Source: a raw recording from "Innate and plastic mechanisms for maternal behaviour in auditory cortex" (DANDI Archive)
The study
The authors image calcium in excitatory or inhibitory neurons of the auditory cortex of female mice while playing pure tones, pup distress calls, or calls morphed in tempo. Virgin females are imaged before and during co-housing with a mother and litter, to ask how much sensitivity to calls is innate and how much depends on experience and oxytocin.

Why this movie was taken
It belongs to a series following mouse NV36 (C57BL/6 virgin female) from the naive baseline to later stages; here she had just begun to retrieve pups, tested every 12 h. Pup calls with changed intervals between syllables were played, but sound times are not stored. Two-photon imaging in vivo of a calcium indicator (type not given) in excitatory neurons; a cell brightens as calcium rises with firing. One grey panel, 232 frames at about 3.9 per second, 0 to 59.14 s, an excerpt (raw frames 206-439 of 1220). Three-frame running mean (0.8 s), slight smoothing, fixed contrast, enlarged 1.5-fold; brief changes are blurred. Not corrected for motion or bleaching, so shifts may be tissue movement. The authors note mirror alignment problems in this session. Scale not recorded; orientation may be rotated or mirrored.

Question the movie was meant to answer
Which excitatory neurons, if any, change their calcium signal while tempo-morphed pup calls are played at this stage of co-housing, and when?

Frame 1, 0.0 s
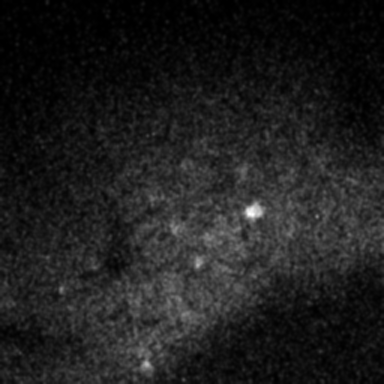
Excitatory neurons of the auditory cortex receive sound-driven input from the thalamus and from one another, while local inhibitory cells, not labelled here, limit how many of them fire. When an excitatory neuron spikes, voltage-gated channels admit calcium, which brightens the indicator and is then pumped out and buffered over hundreds of milliseconds to seconds, so the signal trails the spikes. Pup calls come as a rhythmic train of syllables, and the experiment asks which neurons respond as that tempo is altered, in a virgin female just starting to retrieve pups.

At this moment most of the population appears to be at low calcium. One soma stands far above its neighbours, a few others are faintly visible, and the rest merge into the diffuse glow of neuropil, the mesh of dendrites and axons. Sparse firing is typical of this cortex in other work, but a single frame cannot separate a neuron that is firing from one that simply holds more indicator or is chronically calcium-loaded; a later fall in its signal would favour firing. The dark margins may be a vessel's shadow or uneven illumination from the misaligned mirrors, so silence there cannot be assumed.

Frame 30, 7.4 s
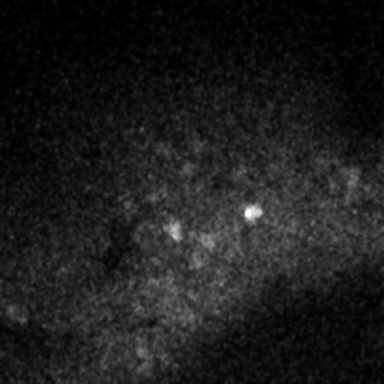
The brightest neuron was firing, not merely rich in indicator. Its calcium fell over about 1.5 s to slightly above the neuropil and stayed low until about 6 s, as pumps and buffers would clear it after a burst, then rose within about 1 s, peaking near 7.2 s above its starting level. A rise faster than the fall points to spike-driven calcium entry and argues against the chronic loading considered earlier.

A second soma nearby, only faint and fluctuating before, starts to gain calcium as the first one peaks. At 7.4 s it is clearly high and still rising while the first has begun to fall, and weaker patches stand out at two distant edges of the labelled tissue. The neuron at the lower edge, bright at the start, has not recovered with them. The surrounding neuropil brightens slightly near 6.3 s but is fading again by 7.2 s, so tissue movement through focus is a poor explanation for the main pair. A shared input, perhaps a call, could recruit this small subset with different delays while inhibition restrains the rest; without sound times, spontaneous network activity is equally possible.

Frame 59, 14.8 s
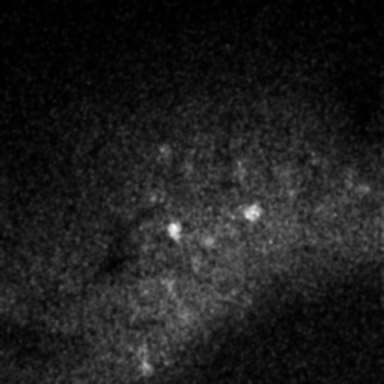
The brightest neuron has fired a second burst, again on its own schedule. Its calcium fell almost to neuropil level by 8.7 s, stayed low through 10.8 s, jumped by 11.3 s, sat at the display's ceiling by 11.5-12.5 s, and is now partway down as pumps and buffers clear it. The fall after the 7.2 s peak took about 1.5 s, much as the first fall did, whereas this one is still under way more than 2 s after the ceiling, so a hidden higher peak or continued spiking probably prolongs it. A cell at the tissue's far edge brightens weakly at the same 11.3 s step, so some excitation may be shared over distance.

The second soma behaves differently: it was brightest, at 8.4 s, when its neighbour was dim and has stayed well above the neuropil throughout, with modest fluctuations. Probably it is firing repeatedly, though high resting calcium or more indicator could add to its signal. This divergence weakens the idea that one shared input drives both. Different tuning or local inhibition could separate them, although a shift in depth can also brighten one cell while dimming another.

The lower-edge neuron fires again: within about 0.8 s, from 13.8 to 14.6 s, its calcium climbs past its starting level, and it has begun to fall by 14.8 s.

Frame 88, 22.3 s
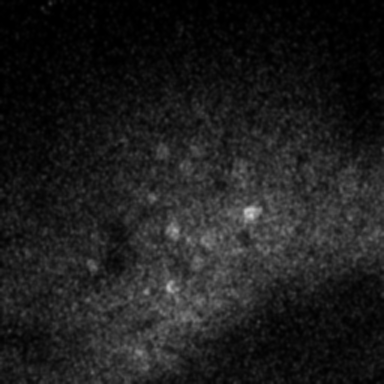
Activity passes through a small, staggered set of neurons, on top of a weak rise shared by the whole tissue. By 16.1 s a previously faint soma on the side away from the deep dark margin fires, together with the cell at the tissue's far edge, and the neuropil across the field brightens by about a tenth. Neuropil signal tracks local field potentials in other cortex (PMC9950142), so a common input may arrive then. The edge cell fades by 17.4 s, while the first soma holds its calcium until about 18 s and halves within the next second. A compact spot beside the vessel-like gap, too small for a whole soma, flares at 16.9-17.4 s and clears by 19 s, perhaps a dendrite or a cap of a cell. The first soma's immediate neighbour lights up at 19.7 s and clears by 22.3 s.

The two prominent somata still diverge. The one beside the gap dips at 17.4 s, recovers within about 1 s, probably through renewed spiking, then decays. The other falls until about 20 s, then rises again from 21 s to a peak near 21.8 s, together with a cell beyond the gap and close behind a second weak neuropil rise. Calcium extrusion and fresh entry thus alternate in both, out of step.

Separate tuning, or recurrent excitation checked by inhibition, could stagger them. Movement may contribute to the brief dip. Without sound times, call responses cannot be distinguished from spontaneous firing.

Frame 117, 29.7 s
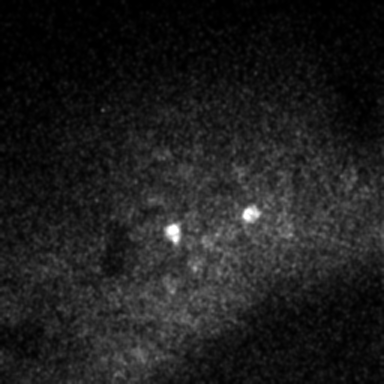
Two neurons reach high calcium together, after firing out of step. A third soma below the gap-side neuron starts first, by 24.1 s, and the gap-side neuron follows and is high by 24.8 s; it declines through 27.1 s, surges by 28.2 s, dips near 29.2 s and is high again at 29.7 s. The neuron farther from the gap is near neuropil level at 25.3 s, strong at 27.1 s, lower at 28.4 s and high again at 29.7 s. The third soma holds a plateau until about 26.9 s and then clears within about a second, so it probably kept spiking for some 2 s and then stopped, without joining the gap-side neuron's second surge.

Partners therefore change from burst to burst, as expected if overlapping inputs and local inhibition recruit different subsets; call-driven and spontaneous firing both remain possible. The farther neuron's rise near 27 s comes with a tissue-wide neuropil rise of roughly a tenth and with renewed calcium in the cell beyond the gap. That cell stays bright through 28 s while the gap-side neuron surges, so one change of focus does not explain their swings, though small depth shifts may still exaggerate them.

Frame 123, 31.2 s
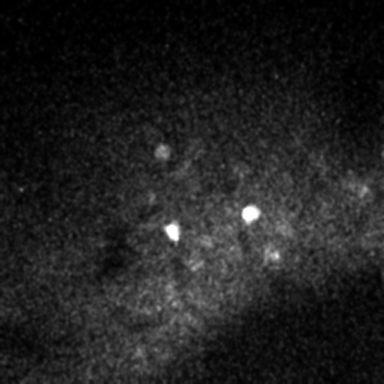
The two leading neurons are still gaining or holding calcium, so they are probably still spiking faster than pumps can clear it. The neuron farther from the gap strengthens most, by about 30.2 s, and neither shows a decline by 31.2 s. Both reach the display's ceiling, however, so a plateau could hide further bursts or a slow decline.

Weaker cells join in two steps. By 30.0-30.2 s a soma well away from the lower dark margin brightens and stays up, while a cell beside the farther neuron rises and then fades over about a second. Near 31.0 s another cell, closer to the dark margin, begins to rise and is clear at 31.2 s, along with the cell at the tissue's far edge and a second gain in the soma far from the margin. The neuropil brightens over the whole tissue with this second step, by about a tenth, so shared excitation is probably drawing in cells with different thresholds or tuning, with a call as one possible source. A slight focus shift could help expose the faint cells, but it explains less well why they rise and fade at different times.

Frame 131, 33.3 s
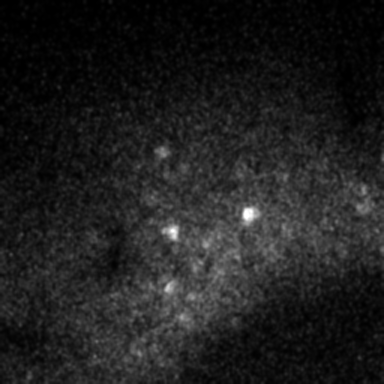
The joint burst is ending: calcium clearance now outpaces spike-driven entry in the two leading neurons. Both stay near the display's ceiling until about 31.7 s and have clearly dimmed by 32.3 s. The gap-side neuron falls fastest, to a low at 32.8 s, and is just turning upward by 33.3 s, while the other levels off from about 32.5 s, still well above neuropil, perhaps because some spiking continues. The weaker cell near the dark margin peaks at 31.5 s, then halves by 32.3 s and sinks almost to neuropil level by about 33 s, consistent with a brief burst; the soma farthest from that margin peaks near 31.6 s and fades more gradually.

The neuropil does not dim with these somata but stays raised to the end of the interval, so a general loss of signal is unlikely and input to the network may outlast the two bursts. As they decline, a small soma below the gap-side neuron strengthens and stands out by 33.0 s, and a second spot beside the fading far-edge cell peaks at the same time. These could be late-recruited cells, but the gap-side neuron's outline also changes around 33.0 s, so a slight focus shift could contribute. The shared decline began earlier, and fits growing inhibition or withdrawal of the drive specific to these two cells.

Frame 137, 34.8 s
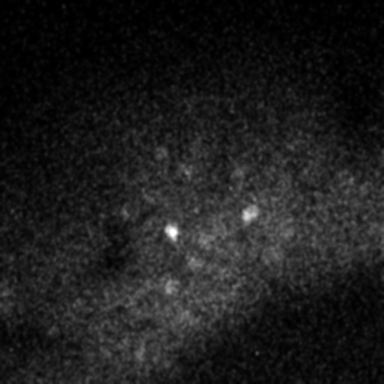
The two leading neurons part again: spike-driven entry has resumed in the gap-side neuron while clearance wins in its partner. The gap-side soma regains most of its calcium between 33.3 and 33.8 s and is the brightest cell by 34.3 s, so its fall was cut short after about a second. The farther neuron, which had levelled off, dims steadily from about 33.5 s but remains well above the neuropil, consistent with its firing slowing or stopping.

The weaker cells gain no new clear member. The small soma below the gap-side neuron fades gradually, as do the soma farthest from the lower margin and the far-edge pair, which suits calcium extrusion after brief firing. The raised neuropil signal also drops back within about a second, by 34.1 s, so the widespread excitation has probably ended and the gap-side neuron's renewed firing has its own source. Different inputs or local inhibition could let one neuron fire again alone. However, its outline narrows as it brightens, so a change in depth may contribute to this exchange. With no sound times, a call response remains unproven.

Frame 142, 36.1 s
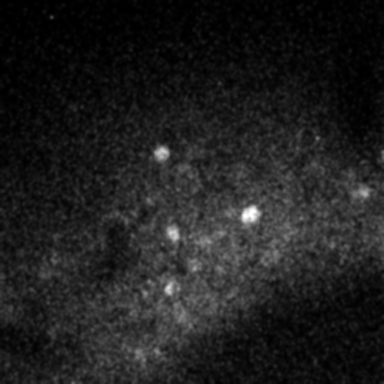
A new set of neurons is being recruited as the gap-side neuron's burst ends. The soma farthest from the lower margin, fading a moment ago, regains calcium first: it climbs from about 35.0 s, reaches a high level by 35.6-35.8 s and is still rising slightly at 36.1 s, so entry still exceeds extrusion. The gap-side neuron declines over the same period, so clearance now outpaces its entry.

Its former partner keeps falling until about 35.8 s, supporting the idea that its firing had slowed, then jumps to near the display's ceiling at 36.1 s. The cell at the tissue's far edge, which joined weakly near 31 s, stands out at that same step, and the small soma below the gap-side neuron strengthens more gradually. The abrupt joint onset suggests a brief common excitation, perhaps a call or a spontaneous network event, added to an earlier, separate drive in the first soma. The neuropil has also begun to brighten, by about a twentieth since 35 s, as a shared input would predict. The rises are staggered and the gap-side neuron falls through them, so one focus shift explains them poorly, though small depth changes may contribute.

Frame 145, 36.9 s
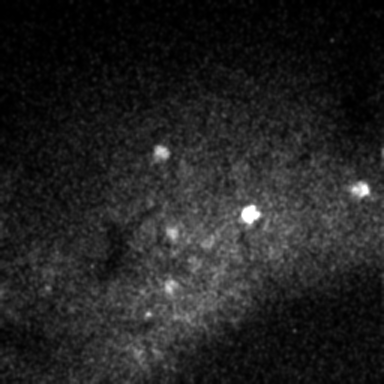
The common excitation suggested at 36.1 s now spreads through the whole tissue while only a few somata fire strongly. The neuropil, the mesh of dendrites and axons, brightens by nearly a fifth to its highest level so far at 36.9 s, and does so in every labelled region, whereas the dark margins gain proportionally about half as much. In other cortex neuropil calcium follows local field potentials (PMC9950142), so widespread synaptic or subthreshold drive is probable, with a depth or brightness fluctuation as a possible contributor.

On top of it, the neuron farther from the gap reaches the display's ceiling by 36.4 s and stays there, so its firing may still match extrusion, but any further rise or early decline is hidden. The far-edge cell climbs from a weak signal to nearly as bright by 36.6 s and then holds. Temporal averaging spreads a sudden onset over about half a second, so the two could have begun spiking almost together.

The gap-side neuron falls to about 36.6 s and then levels off, consistent with calcium clearance after its burst. The small soma below it and the soma farthest from the lower margin both hold their calcium. Broad input with firing restricted by threshold or inhibition would fit; whether a call supplied it is unknown.

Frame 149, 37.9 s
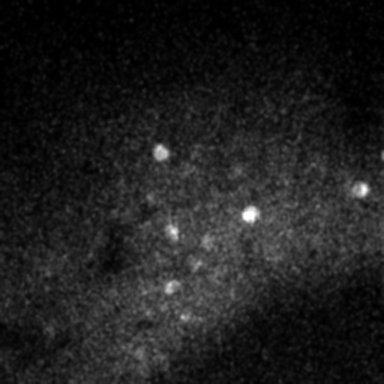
The tissue-wide excitation has passed, and the burst it carried in the farther neuron and the far-edge cell is easing as calcium clearance begins to outpace spike-driven entry. The neuropil has lost most of its gain within a second of its peak. The far-edge cell dims from about 37.4 s. The farther neuron stays at the display's ceiling until about 37.6 s, then its bright core shrinks by 37.9 s, though it is still the brightest cell. Its true peak is hidden, so its decline may have begun earlier.

The gap-side neuron stops dimming and regains some calcium between 36.9 and 37.6 s, suggesting a few renewed spikes as the other two wane. The rise is small and its outline becomes lopsided, so a slight depth change could contribute. The soma farthest from the lower margin holds nearly steady, as sustained firing or slow clearance would allow.

A compact spot toward the lower margin, smaller than a soma, flares at 37.1 s and fades within about a second; it could be a dendrite or part of a cell caught in the common event. The small soma below the gap-side neuron and the far-edge cell now look brighter around the rim than inside, probably because the indicator is largely excluded from the nucleus. No new soma joins, so strong firing remains sparse, with no evident link to a call.

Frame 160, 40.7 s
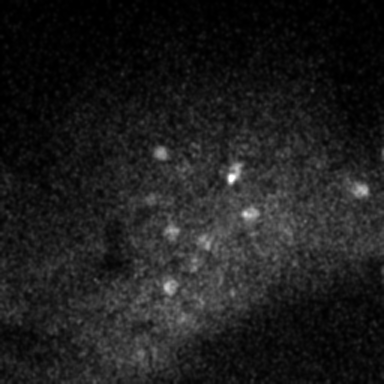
Firing passes to a new site as the recent burst subsides. A structure between the farther neuron and the soma farthest from the lower margin, previously barely above the neuropil, becomes faintly visible by 40.2 s and strongly calcium-loaded by 40.7 s, consistent with sudden spike-driven entry. Its compact bright part adjoins a dimmer one, so it may be a soma with a process, or two cells. Neighbouring somata stay in place without brightening together, and the neuropil does not rise, so movement alone is an unlikely cause and no widespread input accompanies this event.

The farther neuron loses calcium gradually over nearly 3 s, slower than after some earlier bursts, perhaps because sparse spikes offset extrusion. The far-edge cell instead recovers by 38.4-38.7 s, stays high until about 39.7 s, then falls. The soma farthest from the lower margin and the gap-side neuron also fade. With these cells ending separately, differing inputs or local inhibition probably shape burst duration; whether a call triggered the new event is unknown.

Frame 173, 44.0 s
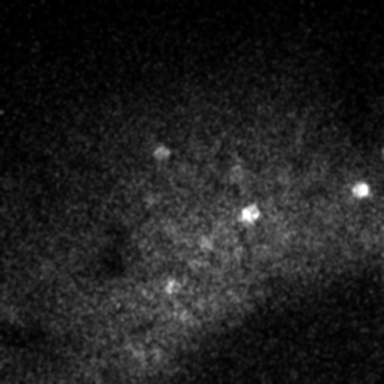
The pair that burst together near 36 s is recruited again, but this time one cell leads. The far-edge cell loses calcium until about 42.2 s, rises sharply by 43.0 s and reaches the display's ceiling. The neuropil brightens across the tissue by about a tenth with this rise, and the small soma below the gap-side neuron gains calcium at the same moment, so a broad input probably arrives then. The farther neuron stays low until 43.5 s, then jumps by 44.0 s. This lag of about a second exceeds what temporal averaging would create, so if they share an input they probably differ in threshold, tuning or inhibition. The soma farthest from the lower margin, nearly lost around 42.5-43.3 s, climbs again together with the farther neuron.

The newly active structure clears its calcium over about 3 s, its compact part staying brightest at first, consistent with one brief burst and little renewed spiking. The gap-side neuron has faded almost into the neuropil and is not recruited.

Several somata, including those beside and below the gap, are faint together at 42.5 s, so a small depth shift may deepen that lull. It explains the staggered strong rises less well. A call or spontaneous activity could drive them.

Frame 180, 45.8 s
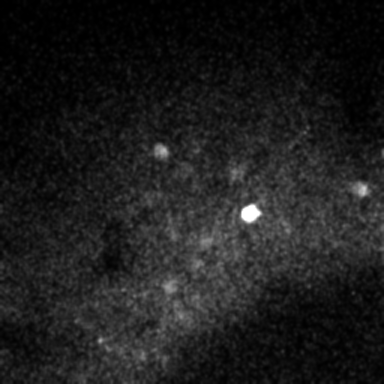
The lead within the pair has reversed: the farther neuron now carries the burst while the far-edge cell, which started it, drops out. The farther neuron's calcium keeps climbing after 44.0 s, and by 44.3 s its whole soma is at the display's ceiling, where it stays through 45.8 s. Continued spiking could sustain this, but calcium falling slowly from a much higher, hidden peak would look the same. The far-edge cell dims from about 44.5 s, most clearly after 45.1 s, so extrusion now outpaces entry. They overlap only briefly, which fits partly shared input with separate durations, perhaps set by local inhibition.

The soma farthest from the lower margin fires strongly with the farther neuron: it rises until about 44.8 s to the level it held near 37 s, then loses about a third of it by 45.8 s. The small soma below the gap fades. The neuropil stays raised until about 44.8 s and then drops by nearly a tenth while the farther neuron remains at ceiling, so its burst outlasts the widespread excitation, and a focus shift poorly explains it. Whether a call drove it remains unknown.

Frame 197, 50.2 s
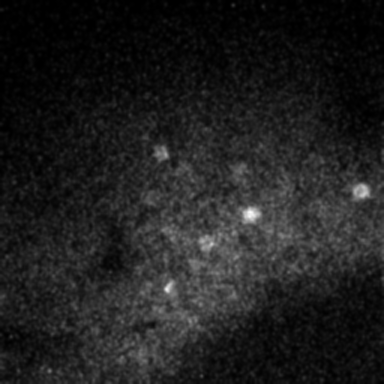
The farther neuron's long burst is giving way to calcium clearance. Its soma stays at the display's ceiling until about 48 s, then its bright core shrinks and it dims to about 49.7 s. It then levels off well above the neuropil, so occasional spikes may still offset extrusion. The hidden peak leaves the true start of decline unknown.

The far-edge cell had not finished: it falls to a low near 46.3 s, then regains calcium to a peak near 47.9 s while its partner is still high, consistent with renewed spiking and partly shared input. The soma farthest from the lower margin peaks with it, at 48.1 s, and so does the cell beside the farther neuron that fired briefly near 30.2 s. Three separated cells rising within half a second suggest another common drive, weaker than that near 37 s. The far-edge cell later dims, shows a bright rim around a darker, probably nuclear, centre, and is gaining calcium again by 50.2 s.

A weak soma between the farther neuron and the gap emerges by 46.6 s, nearly disappears at 49.4 s and returns by 50.2 s. Several other somata are also faint at 49.4 s, so a slight depth shift may explain part of this dip. A brief spot at 49.4 s could be a short firing event or a process crossing focus. A call link remains untestable.

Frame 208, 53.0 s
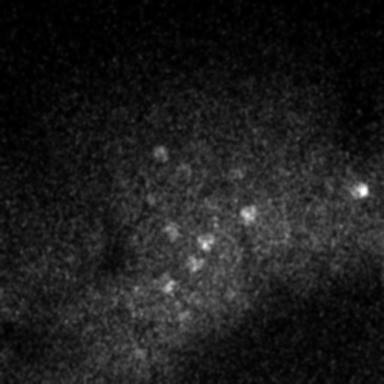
Recruitment shifts to a cluster between the farther neuron and the vessel-like gap, in sequence rather than all at once. The weak soma that returned at 50.2 s gains calcium by 50.7 s, holds to about 51.2 s, then eases without clearing. Its neighbour toward the lower dark margin, the same third soma that fired near 24.6 s, remains faint until 51.2 s, rises by 51.7 s and peaks near 52.2 s. The gap-side neuron, silent since about 43 s, regains a little calcium by 51.7 s and keeps it. Overlapping input or local recurrent excitation could stagger their spiking.

The far-edge cell strengthens by about 51.2 s and stays high until 52.5 s, so renewed entry matches extrusion, while the farther neuron loses calcium slowly. This is another separation of the former pair. The sequence opens with a tissue-wide neuropil rise of about a tenth near 50.5 s, which suggests that the first soma and the far-edge cell answered a broad input and the others followed.

A thin process appears beside the far-edge cell at 51.2 s and fades by 52.5 s, and the small soma below the gap-side neuron changes from a sliver to a broader outline. A slight depth shift may therefore help expose the cluster, though it explains the first soma's earlier rise less well. No call link can be tested.

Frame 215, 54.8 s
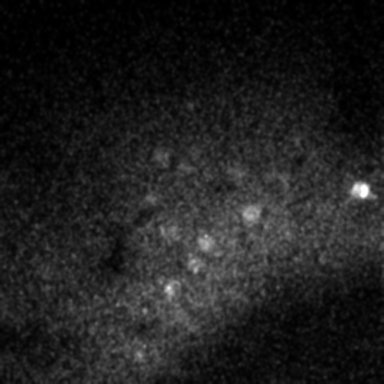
The far-edge cell fires again while the farther neuron is still clearing its last burst. The far-edge cell loses calcium until about 53.8 s, then climbs from 54.3 s and reaches the display's ceiling by 54.5-54.8 s, consistent with renewed spike-driven entry. The farther neuron sinks almost to neuropil level by 54.5 s, so any spiking that had slowed its decline has probably stopped, then partly rebounds at 54.8 s. If that rise lasts, the far-edge cell will have led by more than half a second, as it did near 43 s.

The recruited cluster gains no new clear member. Its first soma dips and recovers, the soma toward the lower margin brightens once more near 54.0 s, the gap-side neuron fades, and the soma farthest from the lower margin also loses calcium. The small soma below the gap-side neuron strengthens by 54.3 s and holds, perhaps through a brief burst.

The farther neuron returns broader and ring-like, so a small depth change may contribute to its rebound. The neuropil climbs by about a tenth between 53.0 and 54.8 s, so these rises again accompany a weak, widespread excitation. Call timing remains unknown.

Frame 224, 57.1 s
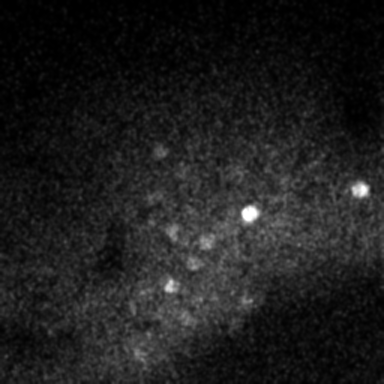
The farther neuron's rebound was the start of a strong burst: by 55.3 s spike-driven entry takes its soma to the display's ceiling, where it stays through 57.1 s. The depth change suggested at 54.8 s is therefore at most a minor contributor. The far-edge cell stays near ceiling until about 56.3 s and then eases, so this repeats the order seen near 43 s, with the far-edge cell leading, this time by about 0.6 s, and its partner firing longer. Partly shared input with different thresholds or inhibition would fit, though two repeats could be coincidence.

The burst also coincides with weak, brief recruitment in the cluster. Its first soma brightens slightly at 55.3 s, with a short process-like extension, probably a dendrite, that soon fades; the gap-side neuron peaks near 55.8 s and drops back within a second. A faint cell at the lower dark margin emerges by 55.8 s and persists, while the small soma below the gap-side neuron holds. The neuropil peaks at 55.0-55.3 s, about a tenth above its 53 s level, just as the farther neuron jumps, and has fallen back by 56 s while that neuron stays high. Broad excitation may thus start a burst that the neuron then prolongs; a call cannot be distinguished from spontaneous drive.

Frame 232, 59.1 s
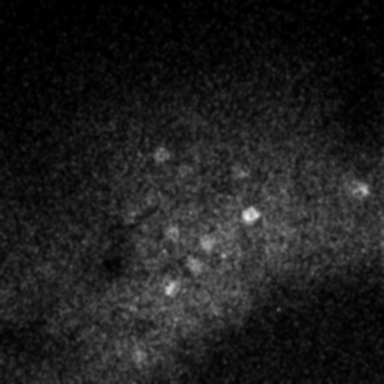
The burst in the farther neuron and far-edge cell is ending, and calcium clearance now outpaces spike-driven entry in both. The far-edge cell is dimming by 57.9 s and is weak and diffuse by 58.9 s. The farther neuron stays at the display's ceiling until about 57.9 s, then falls, and by 59.1 s shows a bright rim around a darker, probably nuclear, centre. The starter again declines first, as after 44 s, which fits partly shared input with longer firing in the partner. The faint cell at the lower margin fades over about 2 s, also consistent with clearance.

Focus probably shifts slightly near 58.9 s: a thin dark line, perhaps a small vessel, appears beside the gap, and the small soma below the gap-side neuron goes from ring to crescent to sliver while its signal hardly changes. The soma farthest from the lower margin regains a little calcium as the neuropil begins to brighten at the very end, so a further weak excitation or the shift could explain it. Both main declines began earlier, so clearance remains the better explanation, though the shift may deepen them. The excerpt ends with strong firing confined to a few staggered cells that cannot be assigned to calls.

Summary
Excitatory auditory-cortex neurons combine thalamic and recurrent input, while inhibition limits how many fire. Spikes admit calcium, which pumps and buffers then clear over seconds. Here a few neurons cycled strongly between calcium entry and clearance, on top of weak rises shared by the neuropil of the whole tissue: about a tenth near 16, 20.5, 27, 31-33, 43, 50.5 and 55 s, and nearly a fifth at 36.9 s.

The neuron farther from the vessel-like gap was bright at 0 s, fell, then fired again by 7.2 s and at 11.3-12.5 s. Its gap-side neighbour kept a different schedule until both were high at 29.7-31.5 s. That burst faded from about 32 s; the gap-side cell recovered alone near 34 s and was almost silent from 43 s to 51 s.

From 36.1 s the farther neuron burst with a far-edge cell. Both were recruited again at 43-48 s and 54.3-58 s, then declined by 59.1 s. Weaker cells joined briefly, including a structure at 40.7 s and a cluster near 52 s, two of whose members had fired earlier. A broad, recurring input filtered by each cell's tuning, threshold and local inhibition probably explains this, though depth shifts distort some changes.

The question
This movie answers the question partly: it shows which neurons changed calcium and when, but not whether calls caused it. The strongest evidence is from the farther neuron (7.2, 11.3-12.5, about 30-31.7, 36.4-37.6, 44.3-48 and 55.3-57.9 s), the gap-side neuron (8.4, 24.8, 28.2-31.5 and 34 s) and the far-edge cell (36.6, 39, 43.0, 47.9, 51 and 54.5 s). The soma farthest from the lower margin rose at about 16, 30, 35.6, 44.5 and 48 s. Frames at 31.2 and 36.9 s show the change of partners. Without sound times, call responses, tempo preference and spontaneous firing cannot be separated. One stage, uncorrected movement and display saturation also prevent conclusions about experience.

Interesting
1. From 16 s the main neuropil rises came every 4.5-7 s, and the far-edge cell's calcium entry tended to coincide with them; the farther neuron and the soma farthest from the lower margin did so less tightly, and the gap-side neuron did not. A repeated sound or slow spontaneous population activity could supply such a drive. Confidence is moderate in the shared rises, low in a true rhythm, which was near chance level. Another excerpt from this mouse at this stage, with the same kind of sound, had fluctuations of similar size but not this spacing, and depth or brightness fluctuation may add to them. The sound log would test it directly.

2. The far-edge cell rose before the farther neuron near 43 s (by 1.0 s) and 54.5 s (by 0.6 s), and declined first. It may have a lower threshold or earlier input. Confidence is low: two cases, and near 36 s the farther neuron was first by about 0.2 s, within the averaging. Faster imaging over many trials, then stimulating single cells, could test lag and connection.

3. The farther neuron's main partner changed from the gap-side to the far-edge cell after about 36 s, although the far-edge cell had already joined it weakly at 11.3 and 31.5 s. Adaptation, a changed stimulus, shifting inhibition or slow drift in depth could do this. Confidence is moderate that the pattern occurred, low about its cause. Depth-corrected imaging with a structural marker and the sound log would test it.

4. The farther neuron stayed at the ceiling for over 3 s after 44.3 s while the neuropil fell back, but after its 7.2 s peak it cleared in about 1.5 s. Firing may outlast its trigger through recurrent drive. Confidence is low, because a hidden high peak would look similar. Unsaturated raw traces or simultaneous electrical recording would distinguish these.

